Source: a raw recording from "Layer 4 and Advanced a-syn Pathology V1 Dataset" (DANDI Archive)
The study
Alpha-synuclein preformed fibrils, which seed Lewy-like aggregates, were injected into mouse primary visual cortex (V1), and neuronal calcium was imaged in vivo: layer 4 in Scnn1a-Cre:GCaMP8s mice at 3-6 months, and Thy1-jRGECO1a mice at 11-13 months.

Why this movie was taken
It is one of many runs collected to follow V1 activity, spontaneous or during visual stimulation. This is live mouse 1805 (Scnn1a-Cre:GCaMP8s), 5 months after injection; the file does not say whether it received fibrils or was a control. "DG" is read as drifting gratings; stimulus times are not stored. Two-photon imaging of GCaMP8s, mainly in layer 4 excitatory neurons; it brightens when they fire and does not label aggregates. Left: fluorescence, fixed contrast. Right: same field, dF/F above each pixel's 30th percentile in the clip, 0% (black) to +102% (white); fine speckle is noise, embossed edges are tissue motion. Single plane, 10 Hz, 4 raw frames averaged per movie frame (0.4 s); 150 frames, 0-59.6 s, excerpted from raw frames 125-724 of 1500. Frames rigidly aligned and smoothed; bleaching not corrected. Scale not recorded; view may be rotated or mirrored.

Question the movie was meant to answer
Which labelled neurons, if any, change their calcium signal during the run, when, and is any activity shared or independent between cells?

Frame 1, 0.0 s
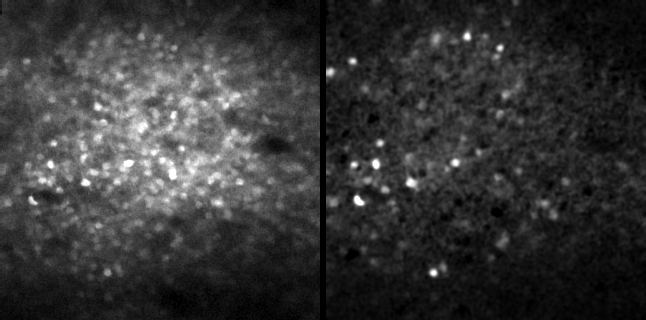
Layer 4 excitatory neurons of mouse V1 make up most of this densely packed field, and they are the main cortical targets of visual input from the thalamus. Each spike opens voltage-gated calcium channels, and the calcium that enters binds GCaMP8s in the cytoplasm. The indicator brightens quickly, then fades over hundreds of milliseconds as the cell pumps calcium out, so bursts outlast the spikes that caused them. Neuropil between the somata, made of dendrites and axons, adds a diffuse glow. The unlabelled dark ovals are probably blood vessels.

At the start, the network is sparsely active. A dozen or so scattered somata stand well above their own baselines, several of them clustered on one side of the field, while most neurons show little. The neuropil is modestly raised, about 12% above its baseline in the middle of the range, so the diffuse network is not at rest. Resting brightness is a poor guide to firing: one of the brightest somata near the centre shows little dF/F, so it probably has high indicator expression or resting calcium, whereas a crescent-shaped soma beside a dark vessel-like gap is strongly elevated.

One frame cannot separate shared drive from coincidence. Gratings could recruit cells with matching orientation preference, and arousal could shift many together. Alpha-synuclein aggregates could alter either pattern, but they are unlabelled and this animal's treatment is unknown.

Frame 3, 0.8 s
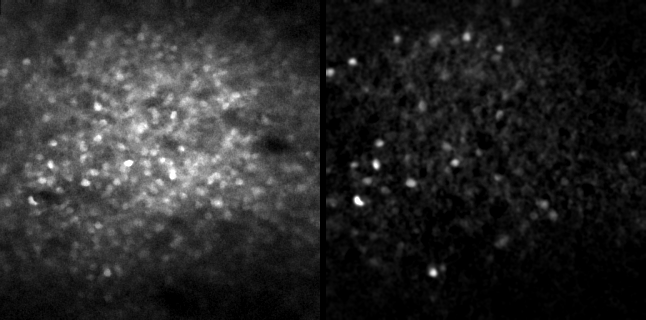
The active cells are mostly winding down, but not in step. The diffuse neuropil signal falls across the field, mainly between 0.4 and 0.8 s, to about a third of its starting height above baseline. The simplest biological reading is the tail of a weak shared input, with dendrites and axons clearing calcium after a brief rise in local activity, although a slight axial shift of the tissue could also dim the whole field.

The somata show cell-specific behaviour on top of this. Several in the clustered group, and one at the upper edge of the field, lose much of their dF/F, as expected when firing slows and calcium is extruded. The crescent-shaped soma and an isolated one in the dim lower region stay strongly elevated, so they are probably still spiking or carrying more calcium. Another soma near the upper edge brightens by 0.8 s while the background falls, pointing to independent firing. No stimulus link can be drawn.

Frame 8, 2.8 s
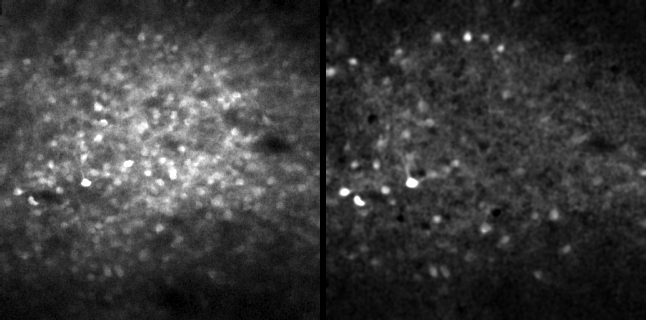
Two neurons start to fire strongly as the layer 4 network climbs out of a deep dip. Whole-field fluorescence drops by about a fifth to a trough at 1.2 s, recovers from 1.6 s in the lower half first, and is back by 2.8 s. The left-edge neuron beside the crescent-shaped soma goes from baseline to saturation at 2.4 s. In the same step a neuron in the clustered group, which had been losing calcium since 0.8 s, rebounds, and by 2.8 s it saturates dF/F and two fine processes light up from it. These are probably proximal dendrites, where back-propagating spikes open calcium channels.

An upper-edge soma and several weaker ones also jump at 2.4 s, more together than chance alignment would readily give, so a shared excitatory drive is possible. Embossing and new dark spots at 2.0-2.4 s show tissue movement, however, and a shift in depth could exaggerate both the dip and the joint recovery; faint somata appearing in the lower field may simply have come into focus. The crescent-shaped soma stays high through it all, while the isolated lower neuron keeps fading through 2.8 s, so its earlier elevation was probably an ending transient.

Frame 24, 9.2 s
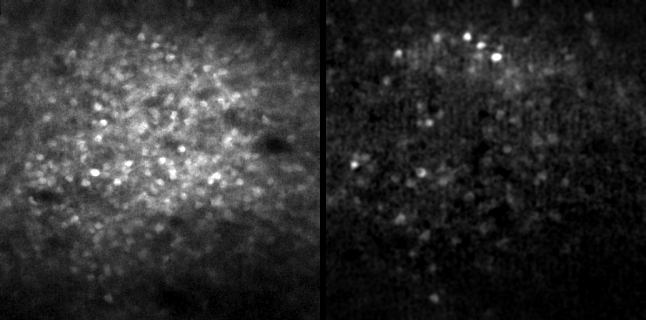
Activity passes from one small set of layer 4 neurons to another, over a broad diffuse rise but with no field-wide somatic burst. The left-edge neuron winds down by about 5.6 s. The clustered burster, its processes already faint at 4.0 s, weakens to 6.0 s but brightens again at 6.4-7.6 s, so it is still firing at intervals. The crescent-shaped soma stays strong through 5.2 s, then declines and is lost by 9.2 s. A different mid-left neuron climbs at 5.6 s, saturates dF/F from 6.0 to 8.4 s and is fading by 9.2 s. That plateau of over 2 s outlasts a single GCaMP8s transient, so it probably reflects repeated spiking. A left-side soma also switches on at 6.8 s and stays strong.

Near the upper edge, a persistently elevated soma is joined by two neighbours by 6.8-7.2 s. By 9.2 s one of these has faded, an adjacent cell has risen and the other is brightest. Their staggered changes argue against strict synchrony.

The neuropil peaks at 6.4 s, strongest in the upper half, just as the mid-left neuron reaches its plateau and several somata join. Shared input would fit, with the staggered cells following it. Several faint lower somata exchange between 4.8 and 6.0 s as embossing subsides, so axial movement may contribute to that turnover.

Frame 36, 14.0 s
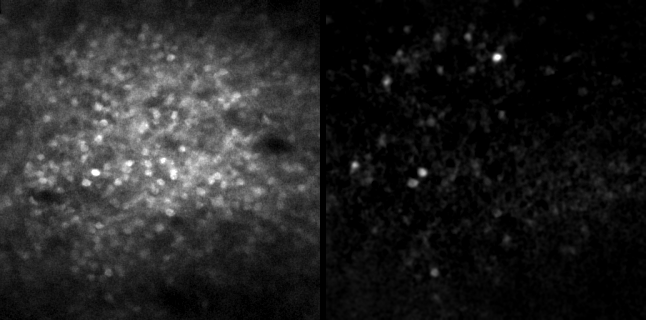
Four layer 4 neurons carry most of the strong activity in this interval, on separate time courses. The brightest upper-edge neuron keeps dF/F saturated throughout, far longer than one GCaMP8s transient, so it is probably firing repeatedly. A second upper-edge neuron and one at the left side stay near saturation until about 12.4 s, then decline. A mid-left neuron, only modestly elevated at 9.2 s, jumps to saturation by 9.6 s and weakens from about 12.8 s. Its fast rise and slow fall suggest a burst followed by weaker firing while calcium is cleared. The soma touching it is the clustered burster that fired from 2.4 s; now it rises only weakly, around 10.8-11.6 s, dips, and is visible again at 14.0 s, so adjacency does not enforce common firing.

The smaller upper-edge neuron that rose at 9.2 s fades by 10.0 s. A soma farther along that edge peaks near 11.6 s and fades.

The diffuse signal falls from 12.4 to 14.0 s, most deeply in the upper half. Reduced local input could explain this, but embossing at 11.6-12.4 s and altered fine structure in the fluorescence make a focal shift equally plausible.

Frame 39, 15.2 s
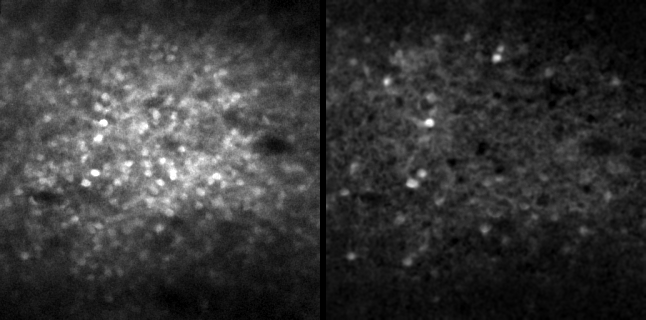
Local input seems to rise across the layer 4 network, while only a few neurons fire strongly. The neuropil recovers slightly at 14.4 s, then brightens broadly between 14.8 and 15.2 s, as expected if many axons and dendrites take up calcium together. Scattered dark, soma-sized spots stay at or below baseline, so not every structure joins in. They also resemble the marks of earlier focal shifts, so axial motion could contribute.

One neuron above the touching pair climbs modestly from 14.4 s, then saturates at 15.2 s, when faint processes appear beside it. These are probably its dendrites, filled by back-propagating spikes. It is the same mid-left neuron that held a plateau at 6.0-8.4 s, so it starts a second episode after about 6 s of near-silence, this time again as the neuropil rises. The pair below trades dominance: the recent burster keeps declining, while its partner, the clustered burster of 2.8 s, strengthens at 15.2 s. The bright upper-edge neuron weakens slightly, a neighbour stands out from 14.4 s, and the left-edge soma fades.

Two returning bursters alongside a neuropil rise hint at shared drive, but the opposing somatic changes show that it does not dictate each cell's firing.

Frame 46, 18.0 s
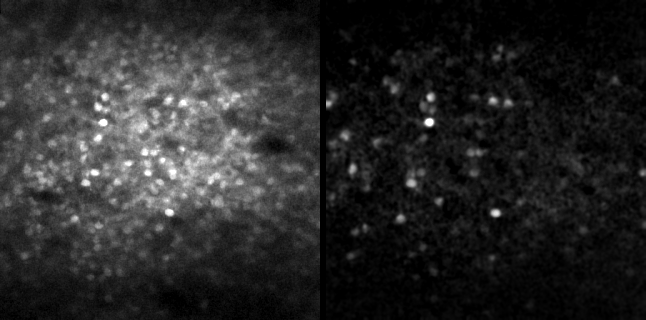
A new set of layer 4 neurons is recruited around a sustained burster, and this is the clearest sign so far of partly shared drive. The burster above the touching pair keeps dF/F saturated throughout, and its process is clearest at 15.6 and 17.2 s, so it is probably spiking repeatedly. Between 16.0 and 16.8 s, a neuron bordering the dim lower region jumps from near baseline to saturation. Left-edge cells, two upper-central neurons and somata just above the burster emerge at 16.8-17.2 s, followed by a central pair by 17.6 s. Common input, possibly visual, could recruit such scattered cells, with local excitation adding later ones.

Other neurons leave: the bright upper-edge cell fades by 16.8 s, while a second upper-left soma joins its neighbour at 15.6 s before both weaken.

The neuropil falls by 16.0 s, partly rebounds at 16.8 s, then dims as these somata stay active. That weakens my 15.2 s use of its rise as evidence of shared drive, and makes pure focal drift unlikely for the new cells.

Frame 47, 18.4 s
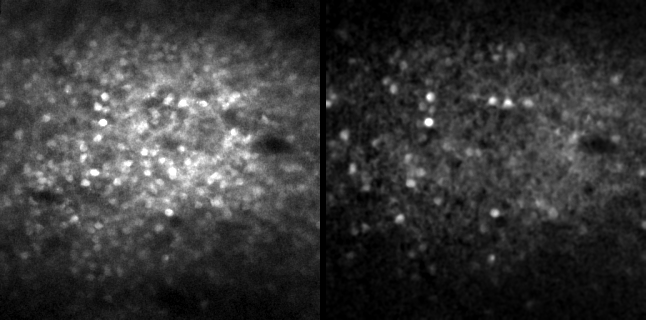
Local input may be rising across part of the layer 4 network while the recruited neurons go separate ways. Within 0.4 s the neuropil brightens broadly, most in the tissue around the large vessel-like gap, where fluorescence gains about a quarter against a tenth near the smaller gap. A uniform light or gain change would not be so uneven, so calcium entering many axons and dendrites is plausible. The gap itself is not a test of this: its faint out-of-focus light rises by nearly a fifth too, and it looks dark in dF/F only because dim tissue is damped there. A new dark spot next to the neuron bordering the dim region suggests that tissue movement also contributes.

The two upper-central neurons strengthen, and a third in their row, barely visible before, now stands out. Its staggered entry fits a shared slower drive or local excitation, but not strict synchrony. Two weaker somata also stand out near the lower border, where a focal shift could reveal them. Meanwhile the central pair fades, the cell below it is lost in the background, and the border neuron weakens, as expected if spiking slows. The burster above the touching pair stays strong, so the general rise does not set each cell's activity.

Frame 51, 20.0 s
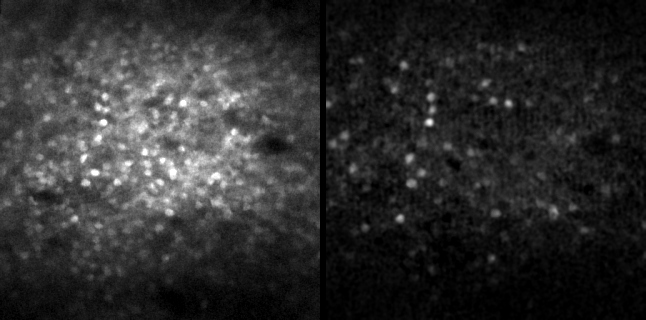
A transient rise in diffuse activity, strongest beside the large vessel-like gap, brings a cluster of layer 4 somata with it and then collapses. The neuropil peaks around 18.8-19.2 s, up to about 40% above baseline beside the gap and 15-30% over much of the rest, and has lost more than half of that rise by 20.0 s. About a tenth of the labelled somata that can be followed begin to brighten in the 18.8 s step, more than chance alignment would give, and this holds after the local diffuse signal is removed. They include a neuron just above the upper-central row, which peaks at 19.2 s and weakens, two upper-left cells, one above the touching pair and two near the lower border. A brief shared input that fills dendrites and axons and pushes some cells to fire fits this well, though embossing at 19.6 s shows that tissue movement shaped part of the fall.

Other neurons keep their own course. The border neuron declines from 18.8 s while the neuropil is still rising, the third cell in the upper-central row nearly disappears by 20.0 s, and the burster stays strong throughout. One lower-border soma, near the left, outlasts the diffuse signal, making firing more likely there than a focal shift. Shared drive therefore recruits some cells without setting the timing of all.

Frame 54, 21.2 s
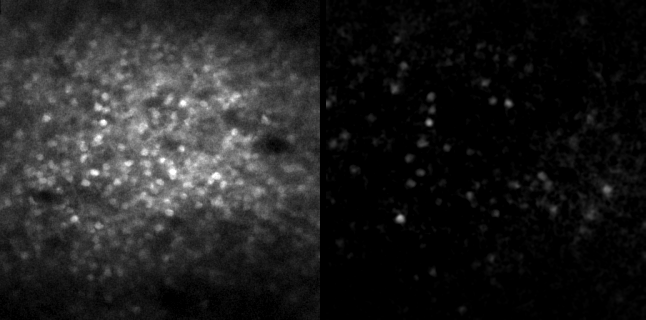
Diffuse activity drains from most of the layer 4 network while a small set of somata keeps firing. The neuropil falls in steps, most steeply between 20.8 and 21.2 s. Dendrites and axons clearing calcium after shared input weakens would do this, though a focal shift could add to it. The side near the large vessel-like gap keeps a faint diffuse signal.

The burster and the two somata above it dim together, as do the upper-central row and the mid-left cells. Part of that common loss is probably the neuropil signal overlapping each soma, so it is weak evidence for synchronised silencing.

The neuron that saturated at the dim border at 16.8 s goes on fading and is only a trace by 21.2 s. The brightest cell is now a different one, the lower-border soma toward the left that emerged at 17.6-18.0 s: it holds its dF/F while everything around it falls, so it is probably still spiking. Against the falling background, a lower-central soma appears at 20.4 s, another toward the gap side at 20.8 s, and one beyond it strengthens by 21.2 s. Their staggered entry favours independent firing.

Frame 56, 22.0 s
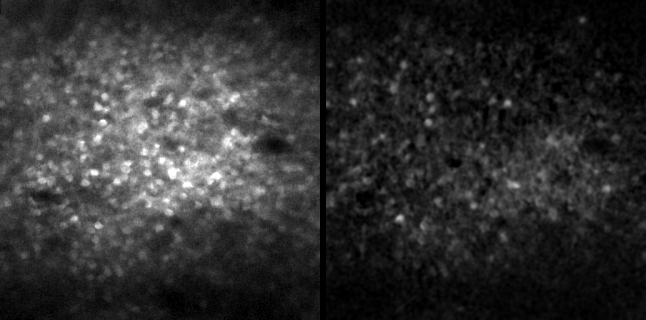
Diffuse activity returns to the layer 4 network within one 0.4 s step, with no matching burst in most somata. A patch of neuropil on the side of the large vessel-like gap brightens first at 21.6 s, and by 22.0 s the rise covers most of the field, still strongest there. Calcium entering many axons and dendrites under a new shared input is plausible, and an uneven rise that starts on one side is not what a uniform light change would do. This is the second rise biased toward that side, which suggests a regional bias in input. However, a labelled soma near the centre now falls below its surroundings and dark streaks lie beneath the upper-central row, so tissue movement probably contributes.

The burster and the two somata above it keep similar dF/F while the background rises, so their own contribution is probably shrinking. The left lower-border soma dips at 21.6 s and is back by 22.0 s, a change no larger than that of the neuropil around it. A soma in the lower centre, toward the gap, strengthens stepwise from 21.2 s, before the broad rise. Firing thus remains partly cell-specific.

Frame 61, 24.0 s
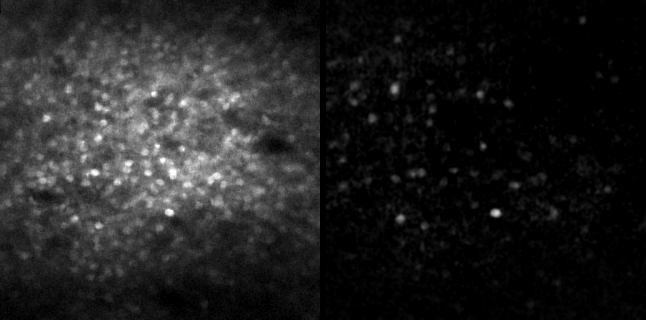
A few layer 4 neurons, some of them returning bursters, fire as the broad input wave passes and collapses. The neuropil stays raised through 22.4-22.8 s, then falls, first on the upper side near the large vessel-like gap, and nearly vanishes by 24.0 s. Reduced local input could explain this, though streaks at 22.8 s show movement and a focal shift may add to it.

The border neuron that saturated at 16.8 s, lying lower-central at the margin of the dim region, fires again: it emerges at 22.8 s, is near saturation from 23.2 s and stays strong as the background drops. Neuropil contamination cannot explain that, and repeated spiking probably does. An upper-left soma that had fired near 15.6 and 18.8 s also switches on again at 22.8 s and then wanes. A small central soma peaks at 23.2 s, and an upper-central one joins only at 23.6 s. The earlier burster and the two cells above it fade.

This sequence, like the recruitment after 15.2 s, allows a shared drive preceding staggered firing. The return of the same cells suggests that such a drive, if it exists, tends to reach a favoured subset.

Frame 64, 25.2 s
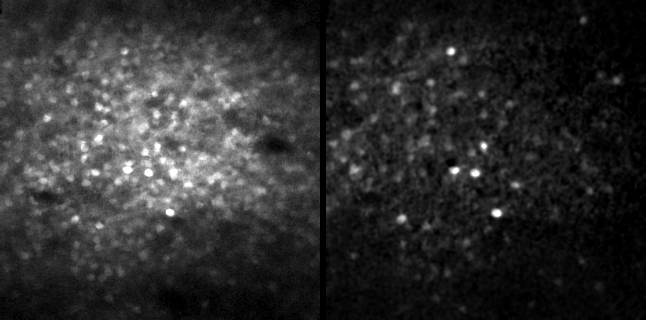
Several layer 4 neurons start firing almost together, the tightest coincidence for some time. Two central-to-lower somata lying close together jump from faint to saturated between 24.8 and 25.2 s, as expected of fresh bursts. A small central soma, probably the one that peaked at 23.2 s, brightens again in the same step, and an upper-edge neuron that switched on at 24.8 s saturates too. Common excitatory input could recruit these separated cells.

The lower-central neuron dips at 24.4 s and then recovers to saturation, so its plateau is better read as repeated bursts. Most other somata change little.

The neuropil climbs modestly from 24.4 s, mainly away from the large vessel-like gap. This weakens the regional bias I suggested at 22.0 s and allows drive to precede somatic firing once more. A dark spot appears beside one of the pair before that cell brightens, so a focal shift may exaggerate its onset; its partner, already visible in the same place, is more securely a firing neuron.

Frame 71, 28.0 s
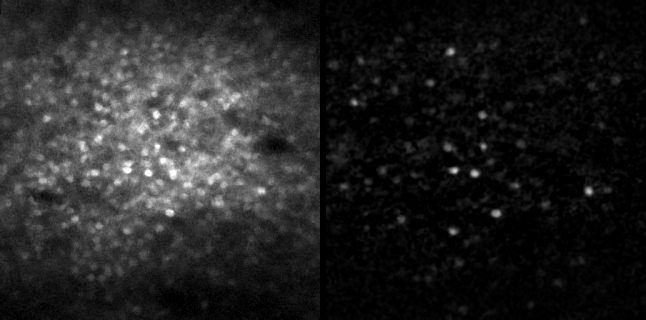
The neurons that fired together at 25.2 s now separate, so shared recruitment, if that is what it was, did not impose a common duration. The close pair stays strongly elevated through 27.6 s and weakens only by 28.0 s, outlasting a single transient and probably reflecting repeated spiking. The small central soma declines to 26.4 s, rises again at 26.8 s and wanes. The upper-edge neuron declines unevenly, and the lower-central neuron, the returning border cell, weakens from about 27.2 s. A soma in the dim lower region appears at 25.6 s, before any diffuse rise, and saturates by 26.8 s.

At 26.8 s the neuropil brightens across the field, most on the side of the large vessel-like gap, and two widely separated neurons, one mid-left and one near that gap, jump in the same step. A brief shared input could do both, and the rebound of the small central soma fits it. The mid-left neuron then wanes while the other persists. An upper-central soma rises at 27.6 s.

The neuropil dips at 27.2 s, brightens with oblique embossing at 27.6 s and collapses by 28.0 s. That texture favours movement for the second rise, so I would count only the first as possible shared drive.

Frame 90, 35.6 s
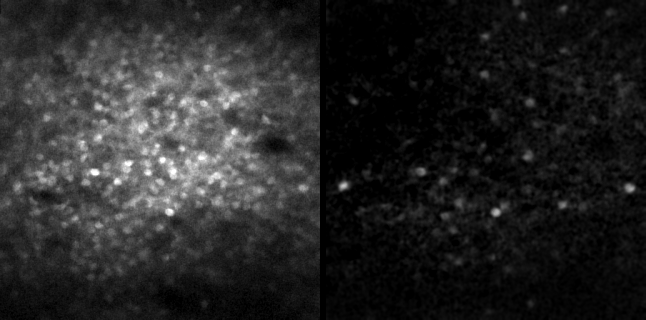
The layer 4 network falls into a deep quiet spell, then returns to broad, low-level activity in which some familiar cells fire again. Diffuse neuropil signal almost vanishes at 28.8 s, one of the deepest dips so far, rises across the field to 30.4 s, wavers, empties again by 33.2-33.6 s and peaks at 34.4 s, strongest on the upper side near the large vessel-like gap. Dendrites and axons filling with calcium under shared input fit this, and the regional bias I weakened at 25.2 s gains some support; focal shifts could still deepen the troughs.

The close pair separates: one cell persists to 30.4 s as its partner fades, and both are lost by 32.0 s. The lower-central neuron strengthens at 29.6 s while the neuropil is still empty, then falls silent from about 31.2 s. The small central soma peaks at 30.4 s, with a short extension that is probably a dendrite, and remains detectable until 34.4 s. The mid-left neuron of 27.2 s is active again at 31.6-34.8 s.

A left-edge neuron, just beside the one that fired at 2.4 s, fires during the second neuropil rise and outlasts it. By 34.8 s a neuron at the opposite edge and the lower-central neuron have also switched on, the latter peaking at 35.2 s. They follow the neuropil by one or two steps, which allows drive before firing, but the 29.6 s episode shows that firing can also lead.

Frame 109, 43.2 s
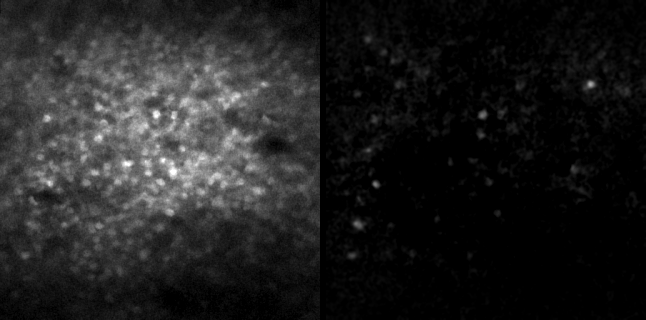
The layer 4 network falls into another deep quiet spell, then restarts with a wave of diffuse activity and a different set of cells. The lower-central neuron dips at 36.0-36.4 s, fires again, stays strong to 39.6 s and fades to a trace by 40.8 s; such repeated plateaus outlast single transients. A neuron beside the large vessel-like gap peaks at 36.8-37.2 s, while many weaker somata stand out at 38.0 s against a silent neuropil, so some cells fire without strong diffuse input.

The neuropil returns from 38.8 s, first near the large gap, without a matching burst of somata, then nearly vanishes with them from 40.4 to 41.6 s. The somata keep their arrangement then, which favours withdrawn shared drive over a large focal shift. Fluorescence has been sinking slowly across the whole field, even within the vessel-like gaps, so bleaching or drift probably makes this lull look emptier than the one at 28.8 s.

By 42.0 s diffuse signal returns on the upper and left sides, with a mid-central soma, already faint at 41.2 s, and left-side cells near the smaller gap. At 42.4 s it peaks and moves its weight to the large-gap side, and in that same step an upper neuron beyond that gap and the upper member of a central pair jump from near baseline. Shared input could recruit them. The mid-central cell soon fades; the others persist weakly to 43.2 s, when altered fine structure and streaks mean a focal shift may contribute.

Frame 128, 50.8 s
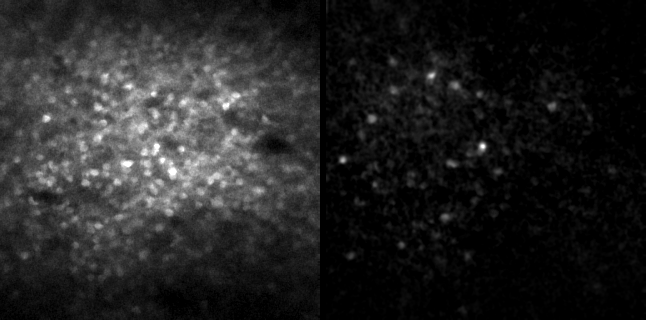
The layer 4 network cycles between near-silence and broad low-level activity, with partly different neurons standing out in each rise. Neuropil signal is nearly gone at 44.0-44.4, 46.8 and 48.8-49.6 s. It returns mainly in the upper half at 45.6 s, across much of the field at 47.6-48.0 s with embossing that shows movement, and again at 50.4 s, lingering on the upper-left side at 50.8 s. Shared input, visual or internally generated, could repeatedly fill axons and dendrites with calcium, though small focal shifts could also dim and restore the field.

The small central neuron that fired at 23.2, 25.2 and 30.4 s bursts again from 45.2 s, peaks at 46.0 s and declines to a trace by 48.4 s. It then nearly saturates at 50.4-50.8 s with several upper-left somata and a left-edge cell. It may therefore share drive with the neuropil, since each of these bursts falls on a diffuse rise, but its partners change. At 46.0-46.4 s a lower neuron bordering the dim region peaks as local neuropil there rises and the upper half empties, and weaker neighbours are visible by 47.2 s, suggesting regional input, or tissue tilt.

The upper member of the 43.2 s central pair persists faintly at 44.4 s and brightens again at 45.6 s, making firing likelier than my focal-shift caution implied.

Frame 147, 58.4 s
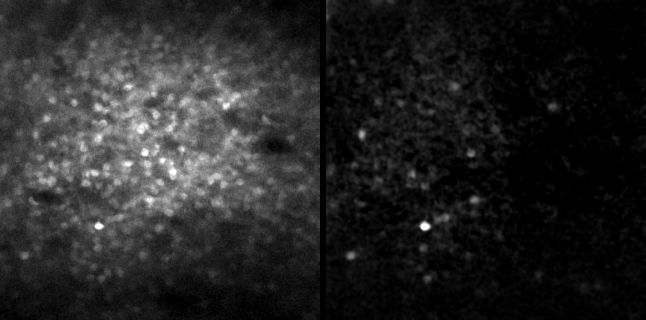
The layer 4 network sinks into a long lull, broken by a sudden broad diffuse rise and then by the joint start of a few neurons. The somata active at 50.8 s fade with the neuropil by 51.6 s, recover weakly at 52.4-52.8 s and leave only traces by 53.2 s. The somata keep their arrangement, so a withdrawn shared drive is plausible, although bleaching or slow drift makes this late trough look emptier than it is.

At 55.6 s diffuse activity fills nearly the whole field for a single step, one of the largest rises in many seconds. It starts on the lower side near the large vessel-like gap at 55.2 s, stays strongest there, and is mostly gone by 56.0 s. A quarter of the labelled somata rise less than half as much as the neuropil around them and a few stand out as dark spots, so axons and dendrites filling with calcium explains it better than a change of light level. No strong somatic burst accompanies it.

About 1.6 s later, at 57.2 s, three separated neurons jump in one step: one bordering the dim lower region, which reaches saturation by 57.6 s and stays there, a mid-left neuron, and a neighbour of the earlier central burster. The upper-left neuropil is only faintly raised then and brightens clearly at 58.4 s, so it did not trigger them. Their coincidence suggests common input, but the tissue is moving at 56.8-57.2 s, so their joint onset needs caution; the persistence of the brightest to 58.4 s makes repeated spiking likely.

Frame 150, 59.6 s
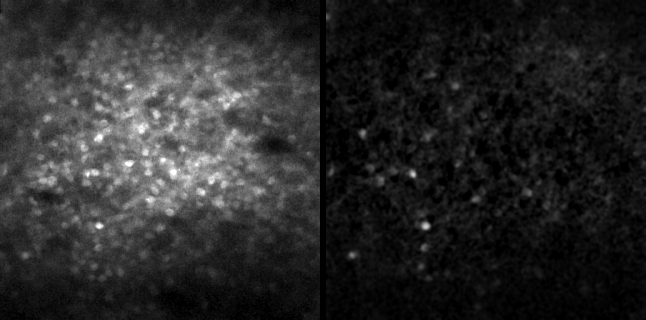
The layer 4 network ends the clip with another broad diffuse rise and no strong somatic burst. The upper-left neuropil signal is largely gone by 58.8 s. After near-silence in the upper half, neuropil brightens across most of the field between 59.2 and 59.6 s, including the side near the large vessel-like gap. About a third of labelled somata rise less than half as much as the neuropil around them, and many soma-sized spots stay dark, as expected if axons and dendrites take up calcium while those cells stay quiet, though a focal shift remains possible.

The neuron bordering the dim region weakens from 59.2 s, before this rise, and a faint line beside it, possibly a dendrite, fades too. A second mid-left neuron strengthens at 58.8 s, during the trough, and persists. A soma toward the gap side becomes distinct with the neuropil at 59.6 s.

Strong firing therefore stays sparse, while the diffuse background is widely shared. The same contrast is known from layer 2/3 of mouse V1, where neuropil is coherent over at least 200 µm and cell pairs are much less correlated [PMC5519560]. Without stimulus times the source of the background is unknown, and no disease effect can be inferred.

